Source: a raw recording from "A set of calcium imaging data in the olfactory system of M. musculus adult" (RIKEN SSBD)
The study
Two-photon calcium imaging in living adult mice compares activity during nasal airflow and during odors at several dilutions, at successive stages of the olfactory system. The archive holds many such recordings; this one was not picked for what it shows and may be uneventful.

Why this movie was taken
It is one trial of a concentration series that also includes a blank, other dilutions and octylamine. The mouse is tracheotomized, with artificial sniffing at one cycle per 0.6 s (inferred). Olfactory bulb mitral/tufted cells, probably their dendrites in glomeruli (inferred), express GCaMP3 (brighter when calcium rises). Odor: 'Pna', probably phenethylamine, 1:2700 (from the file label). Stimulus times are unknown. Both panels show the same 509 x 24 µm strip. Top: fluorescence in gray, lightly smoothed. Bottom: dF/F against the mean of 37-42 s, blurred: black no change, red +30%, yellow +80%, white +150% or more, blue -25%, cyan -50%. There are 377 frames, 0.106 s apart, each the mean of 3 scans, covering 37.0-76.9 s of a 77 s recording. Detector offset is not subtracted; motion and bleaching are not corrected. No structures are labelled.

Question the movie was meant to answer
Does mitral/tufted cell fluorescence change during a trial with this odor dilution, and if so where, when and in which direction?

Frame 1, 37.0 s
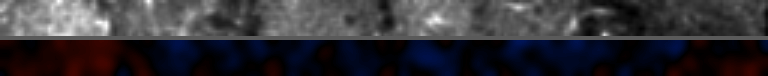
The mitral and tufted cells of this olfactory bulb are near rest, with small differences in calcium along the strip. They are the bulb's output neurons: each normally sends an apical dendrite into one glomerulus, where axons of sensory neurons sharing one odorant receptor release glutamate onto its tuft. Periglomerular, short-axon and granule cells inhibit them, so an odor can raise or lower their firing. GCaMP3 follows the calcium that enters with spikes and synaptic input, smoothing it over hundreds of milliseconds.

The mottled, fairly continuous signal fits dendritic neuropil, probably several glomeruli side by side, with the brightest patch at one end holding denser or more active tufts. Dark gaps are probably vessels or unlabelled cell bodies.

That bright patch and the opposite end sit slightly above their own 37-42 s average, while much of the tissue between is slightly below it. Because this frame belongs to that average, the differences may reflect spontaneous or airflow-locked activity, noise or slight movement, and cannot be called an odor response. Artificial sniffing itself can drive sensory neurons mechanically, so the test is whether probable phenethylamine, at 1:2700, adds to or suppresses this ongoing activity, and in which glomeruli.

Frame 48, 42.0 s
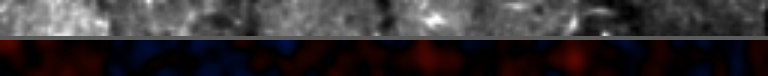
The mitral and tufted dendrites already pulse with the artificial sniff, without moving to a new activity level. Calcium rises and falls once every 0.60 s, by about 11% from trough to peak in the bright patch, 6-8% in the neuropil beside it and in the dendrites beyond the second central gap, and only about 3% between the two gaps and 2% at the far end. The patch's slightly high start was therefore one phase of this cycle.

Uneven modulation is what glomeruli with different sensitivity to airflow would produce: each artificial sniff probably excites mechanosensitive sensory axons, then local inhibition and calcium clearance let the signal fall. In other mice artificial sniffing alone drove sensory axons in about half of all glomeruli, to differing degrees (PMC13116878). The neuropil beside the patch adds slower changes of its own, with stronger pulses near 37.8 and 39.5 s and a low after 41 s. Structures hold their positions to within a fraction of a micrometre, so sideways movement is not the main cause, though a rhythmic focus change is harder to exclude. Since this interval defines the baseline, an odor response must exceed these swings.

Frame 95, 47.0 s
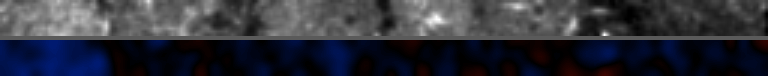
The mitral and tufted dendrites keep following the 0.6 s sniff around rest, with no sustained odor-like rise. The fall at 42.8 s, the rise at 44.4 s and the fall at 45.3 s are troughs and a peak of this shared rhythm, made larger in the neuropil beside the bright patch by its slower changes. The far end adds one brief event of its own, rising about 6% near 43.3 s and fading within a second, probably spontaneous firing because it does not recur.

By 47.0 s the two regions differ: the neighbouring neuropil is back near baseline, while the bright patch is about 8% below it, with a sharp edge at its border. That edge suggests the patch is one glomerulus whose tufts share the same input and local inhibition. Part of the difference is timing, because the neighbour's pulse follows the patch's by about 0.04 s and both are falling from a peak at 46.8 s. The dip is no deeper than the one at 45.3 s, so it gives no evidence of odor suppression.

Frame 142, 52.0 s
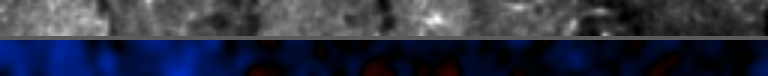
The mitral and tufted dendrites beside the bright patch share its sniff rhythm but carry slower activity of their own. At 48.7 s this neighbouring neuropil peaks about 6% above baseline, from the patch's sharp border to the first dark gap, while the patch's pulse in the same cycle barely reaches baseline. By 50.3 s the relation has reversed, with the neighbour about 8% low through several cycles and the patch still pulsing between roughly -12% and -4%. Independent slow changes on one shared pulse support two glomeruli with different receptor input and local inhibition.

The neighbour's rise lasts only a few sniffs, so it is probably a spontaneous or airflow-driven burst, with inhibition and calcium clearance ending it. The patch has drifted lower than at the start while its pulses continue, which argues against a steady odor suppression silencing it; slight bleaching could contribute. Dendrites just beyond the second gap give one larger pulse, about 9% above baseline at 51.6 s, then return to their usual swings. No sustained odor response is evident yet.

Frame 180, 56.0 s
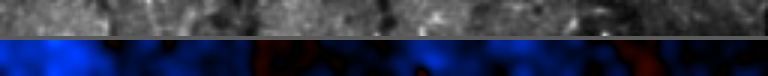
The mitral and tufted tufts of the bright patch miss one sniff pulse at the end of this interval and sink to their deepest dip so far. They keep pulsing until about 55.1 s, then calcium slides from 12% below baseline at 55.4 s to about 19% below at 56.0 s, without the peak due near 55.7 s. The loss fills the patch and largely stops at its border, while the neighbouring neuropil still gives a small pulse near 55.8 s.

Beyond the second dark gap, dendrites also stop pulsing and fall to about 10% below baseline by 56.0 s, dimming the brightest spot there. The blank trial of this strip shows a similar fall in these dendrites from about 55.5 s, so switching of the air stream, rather than odor, probably reduces their mechanical drive. The patch pulses upward then in the blank but dips in the odor trials, including octylamine, so a brief odor-related inhibition or a difference in odor-line airflow remains possible there. A process near the gap begins to brighten as the spot dims; structures do not shift sideways, so local calcium or a slight focus change is likelier than displacement.

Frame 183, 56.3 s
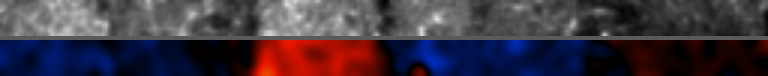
The mitral and tufted tufts between the two central dark gaps switch on together, the first clear excitation of this trial. They sit near baseline at 56.0 and 56.1 s, then calcium climbs to about 13% above it at 56.2 s and 23% by 56.3 s. The signal fills the territory almost to both gaps while structures hold position, so one glomerulus activated as a unit is likelier than motion. This region had been among the least modulated, and it stays at rest in the blank trial, so the jump marks odor arrival. Sensory axons sharing a receptor probably released glutamate together, with tufted-cell excitation and glutamate spillover recruiting the whole tuft.

The bright patch recovers from about 19% to 8% below baseline as its pulse returns. Its dip preceded this activation and eases as it grows, which argues against lateral inhibition from this glomerulus and makes lasting odor suppression unlikely. Dendrites just beyond the second gap stay about 8-10% low, as they also do around this time in the blank. Recurrence with later sniffs would strengthen the odor interpretation.

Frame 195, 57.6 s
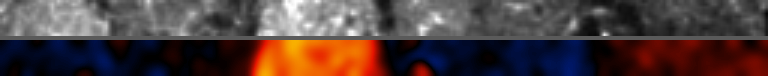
The activated glomerulus between the two central gaps is now driven in pulses, each stronger than the last. Calcium in its mitral and tufted tufts sags from the first peak to about 12% above baseline at 56.6 s, climbs to about 41% at 56.9 s, falls back to 25% at 57.2 s and reaches almost 50% by 57.5-57.6 s. Peaks about 0.6 s apart match the sniff cycle, so sensory axons probably release a fresh volley of glutamate with each inhalation. Incomplete calcium clearance, slow GCaMP3 decay and rising odor concentration could all build the staircase. The repetition strengthens the odor interpretation.

Dendrites at the far end rise by almost 10%, from about 57 s, probably a weak second response because the blank shows no such rise at this time. The bright patch resumes its swings, and the dendrites beyond the second gap keep small pulses while staying mildly low. Neither deepens as activation doubles, giving little sign of lateral inhibition. The process near that gap brightens gradually over these sniffs without moving, so it may be a locally active dendrite or cell, though a slight focus change is possible.

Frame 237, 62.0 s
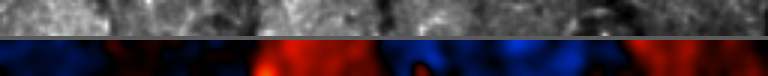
The mitral and tufted tufts of the activated glomerulus climb to a sniff-modulated plateau, hold it for about 3 s, then begin to lose their drive. Calcium pulses peak at about 60% above baseline from 58.1 to 61.1 s and sag to 30-40% between, so the 59.1 and 60.6 s values are a trough and a peak of this rhythm. A weaker pulse reaches only 37% at 61.7 s, and the signal then drops to just under 20% by 62.0 s, probably because odor is leaving; receptor adaptation or presynaptic inhibition could also contribute. The pulses now lead those of the bright patch by about 0.07 s, whereas this glomerulus's faint airflow pulses lagged them by about 0.1 s. Odor has thus advanced its phase in the sniff.

Dendrites beyond the second gap stay about 6% low with weaker pulses, a mean fall no larger than in the blank, so altered airflow is likelier than lateral inhibition. The neuropil beside the bright patch fires larger pulses at 59.4, 60.0 and 61.7 s, up to 10%, like its earlier bursts. The far end climbs to 10-15% and follows each sniff, consistent with a weak odor response.

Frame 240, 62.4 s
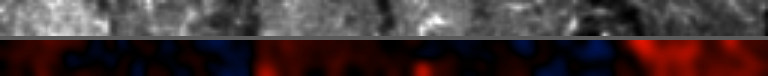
The mitral and tufted tufts of the activated glomerulus lose nearly all their remaining drive. Calcium falls from just under 20% above baseline at 62.0 s to about 5% at 62.4 s, steeply first and then more slowly, as expected when input stops and pumps and buffers clear calcium while GCaMP3 releases it. No new pulse interrupts the fall, although the interval covers about two-thirds of a sniff cycle. This favours the odor leaving, though the next cycles must confirm it.

Dendrites beyond the second gap rise from about 7% below baseline to slightly above it, and the bright patch from about 5% below to 3% above. The dendrites regain a full sniff pulse here, as they do at nearly the same time in the blank, so restored airflow through the nose explains this better than relief from lateral inhibition.

The far end stays raised by about 10-17% and still pulses, outlasting the main glomerulus. Its tissue does not shift, and the blank shows no such rise, so slowly decaying odor drive or calcium is likelier than movement. Calcium lingering at the main glomerulus's first border falls with the tufts.

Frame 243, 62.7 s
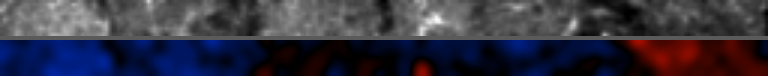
The activated glomerulus has returned to rest, while its neighbours keep cycling, so the odor drive has probably ended but the airflow drive has not. Calcium in its mitral and tufted tufts slips from about 5% above baseline to roughly baseline. No pulse has appeared since 62.0 s, a full sniff cycle, which supports odor departure over a missed phase.

The bright patch falls from slightly above baseline to about 10% below in 0.3 s, and the neuropil beside it from baseline to about 7% below. The patch's lows near 62.1 and 62.7 s bracket the 62.4 s peak, one 0.6 s cycle. Sensory input probably excites these tufts briefly, then inhibition and calcium clearance lower them. The rise was therefore airflow-locked rather than relief from lateral inhibition.

The raised spot at the glomerulus's first border fades with the tufts, as lingering calcium would. The far end stays about 10% above baseline and the process beyond the second gap stays bright, each in place, so both outlast the main response by local calcium or, less probably, a focus change.

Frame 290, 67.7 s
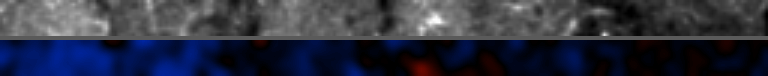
The odor-driven glomerulus stays quiet, and the far end now follows it back to rest. Calcium in the far-end tufts, still about 10% above baseline at 62.7 s, falls from about 63.2 s, bumps briefly near 64.3 s and is at baseline by 65.2 s, where it remains. This rise began during the odor response and faded only 2-3 s after the main glomerulus. The other dilutions of this odor show a similar rise and late fade, and the blank does not, so a second, weakly driven glomerulus is likely. Lingering odor, prolonged dendritic firing or slow calcium clearance could delay its decay.

The main glomerulus sits at or just below baseline through differing sniff phases, without renewed pulses, which confirms that odor drive has ended. The bright patch keeps swinging every 0.6 s, from about 4% below baseline at a 63.5 s peak to 15-17% below in the troughs at 64.4 and 66.8 s. Its slow descent fits airflow modulation on slight bleaching or declining activity better than odor-specific suppression. The process beyond the second gap fades near 65 s and brightens again after 66 s without shifting, as fluctuating local calcium would.

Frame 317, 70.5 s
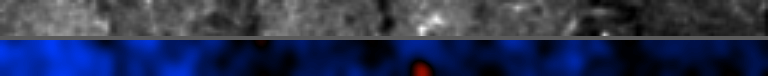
The bright patch's mitral and tufted tufts still follow the airflow rhythm until the very end of this interval, while the odor-driven glomerulus stays at rest, slightly below baseline. Calcium in the patch dips to about 17% below baseline at 68.6 s, recovers to about 9% below at the 70.1 s peak, then drops to about 19% below in 0.4 s. Peaks recur every 0.6 s from 67.8 to 70.1 s, as expected if each sniff brings sensory excitation followed by local inhibition and calcium clearance. The swing is about 7%, smaller than the 11% at the start of the trial.

The neighbouring neuropil and dendrites beyond the second gap share the 70.5 s drop. No structure moves sideways with the rhythm by more than a small fraction of a micrometre, so shared airflow drive is likelier than tissue movement, though focus could change. The patch's recoveries fall short of baseline, perhaps through bleaching or slowly declining activity. The process beyond the gap is bright again together with the brightest spot beside it, which favours local calcium over displacement.

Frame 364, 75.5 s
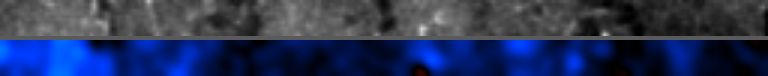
The mitral and tufted tufts of the bright patch stop pulsing and settle into a sustained low, almost certainly because artificial sniffing has stopped. After the 70.1 s pulse calcium slides to about 25% below baseline by 71.0 s and stays there through 75.5 s. The 0.6 s rhythm disappears in every glomerulus at once, and the neighbouring neuropil, the dendrites beyond the second gap and the far end sink too, by about 5-11%. All five trials examined, the blank included, show the same loss near 70.3 s, so it belongs to the protocol, not to odor suppression. Without airflow these tufts lose their mechanically driven sensory input, which shows that the starting baseline included that drive.

The odor-driven glomerulus falls only about 2% further, as expected if airflow barely drives it. The deepest losses are in the regions that had pulsed most. Beyond the second gap, the brightest spot dims with the rest while the process beside it loses less; structures do not shift, so this need not be displacement. No odor response returns.

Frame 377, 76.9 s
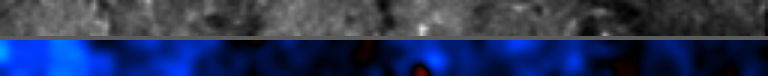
The mitral and tufted cells stay quiet to the end of the trial, with no sniff rhythm in any glomerulus. The bright patch remains about 25% below baseline, deepest at about 30% in its brightest part, through more than two 0.6 s cycles. The blank ends in the same silent low, so this is the state of these tufts without airflow-driven glutamate input. Bleaching is too slow to have caused the step, though it may deepen the low.

The odor-driven glomerulus stays close to baseline with only small flicker, as expected if it depended on odor more than airflow. The process beyond the second gap and the dimmer dendrites beside it stay fixed in place.

Overall, this trial shows one strong, sniff-paced excitation between the two central gaps from about 56.2 to 62.4 s, a weak and slower response at the far end, and no convincing odor-specific suppression. The strong excitation is absent from the blank and the one octylamine trial examined, and recurs at two other dilutions of the same odor, so the response is to probable phenethylamine; the chemical name itself is still read from the file label.

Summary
Mitral and tufted cells carry the olfactory bulb's output. Their tufts receive glutamate in glomeruli from sensory axons that share a receptor, and local interneurons inhibit them. From 37 to 55 s most of these dendrites pulsed around rest every 0.60 s with artificial sniffing. The bright patch swung most, by about 10%; its neighbour added slower bursts, so they are probably separate glomeruli.

At 55.3-56.1 s the patch and the dendrites beyond the second gap missed a pulse and dipped. At 56.2 s the tufts between the two central dark gaps switched on together. Calcium peaked every 0.6 s, climbing from 23% above baseline to about 60% by 58.1 s and holding until 61.1 s, as expected if each sniff delivered new odor-driven input. It fell to just under 20% at 62.0 s and to baseline by 62.7 s. The far end rose by 10-15% from about 57 s and recovered by 65.2 s.

Near 70.3 s the rhythm stopped everywhere and the patch sank to about 25% below baseline. The blank does the same, so artificial airflow almost certainly ended.

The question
Yes. Fluorescence rises strongly in one probable glomerulus between the central gaps, from 56.2 to about 62.4 s. The frames at 56.3 and 57.6 s show its growth, 62.0 s its decline and 67.7 s its return to rest. A weaker rise at the far end, visible at 62.0 s, is slower to start and to fade. Both recur at 1:300 and 1:8100 and are absent from the blank; octylamine 1:8100 leaves the central glomerulus at rest but strongly drives the far end, which is therefore responsive tissue. The bright patch may rise a few percent during the odor, a weak effect.

No lasting decrease is convincingly odor-specific. The dendrites beyond the second gap sit about 5% low from 55.3 to 62.2 s, but the blank shows an equal fall, probably from a change in airflow. The patch's dip at 56.0 s lasts under a second, and its late low comes with the end of airflow. Stimulus times are not recorded, and the odor's name is read from the file label.

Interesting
1. The odor advanced the responding glomerulus within the sniff. Its faint airflow pulses lag the bright patch by about 0.1 s, but its odor pulses lead by 0.07 s. The other two dilutions examined shift similarly; the blank and octylamine do not. Odor may recruit sensory axons earlier than airflow does. In other mice, losing mechanosensation impaired phase coding in these cells (reviewed in PMC6768483). Confident of the shift, less of the cause: record sniff pressure and image glutamate release.

2. The response built over about four sniffs. Odor accumulation, short-term facilitation or slow GCaMP3 decay could explain this. Confident of the build-up, unsure of the mechanism: measure odor concentration with a photoionization detector and image presynaptic calcium.

3. The central glomerulus barely followed airflow, whereas the bright patch lost most when airflow ended. Their sensory neurons may differ in mechanical sensitivity. Confident of the contrast: vary airflow strength without odor, with a calcium-insensitive marker to exclude focus change.

4. The far end faded 2-3 s after the main glomerulus. It may hold weakly driven tufts with prolonged firing, or receptors that lose odor slowly. The delay is moderately secure, its cause unknown: record from mitral and tufted cells there.

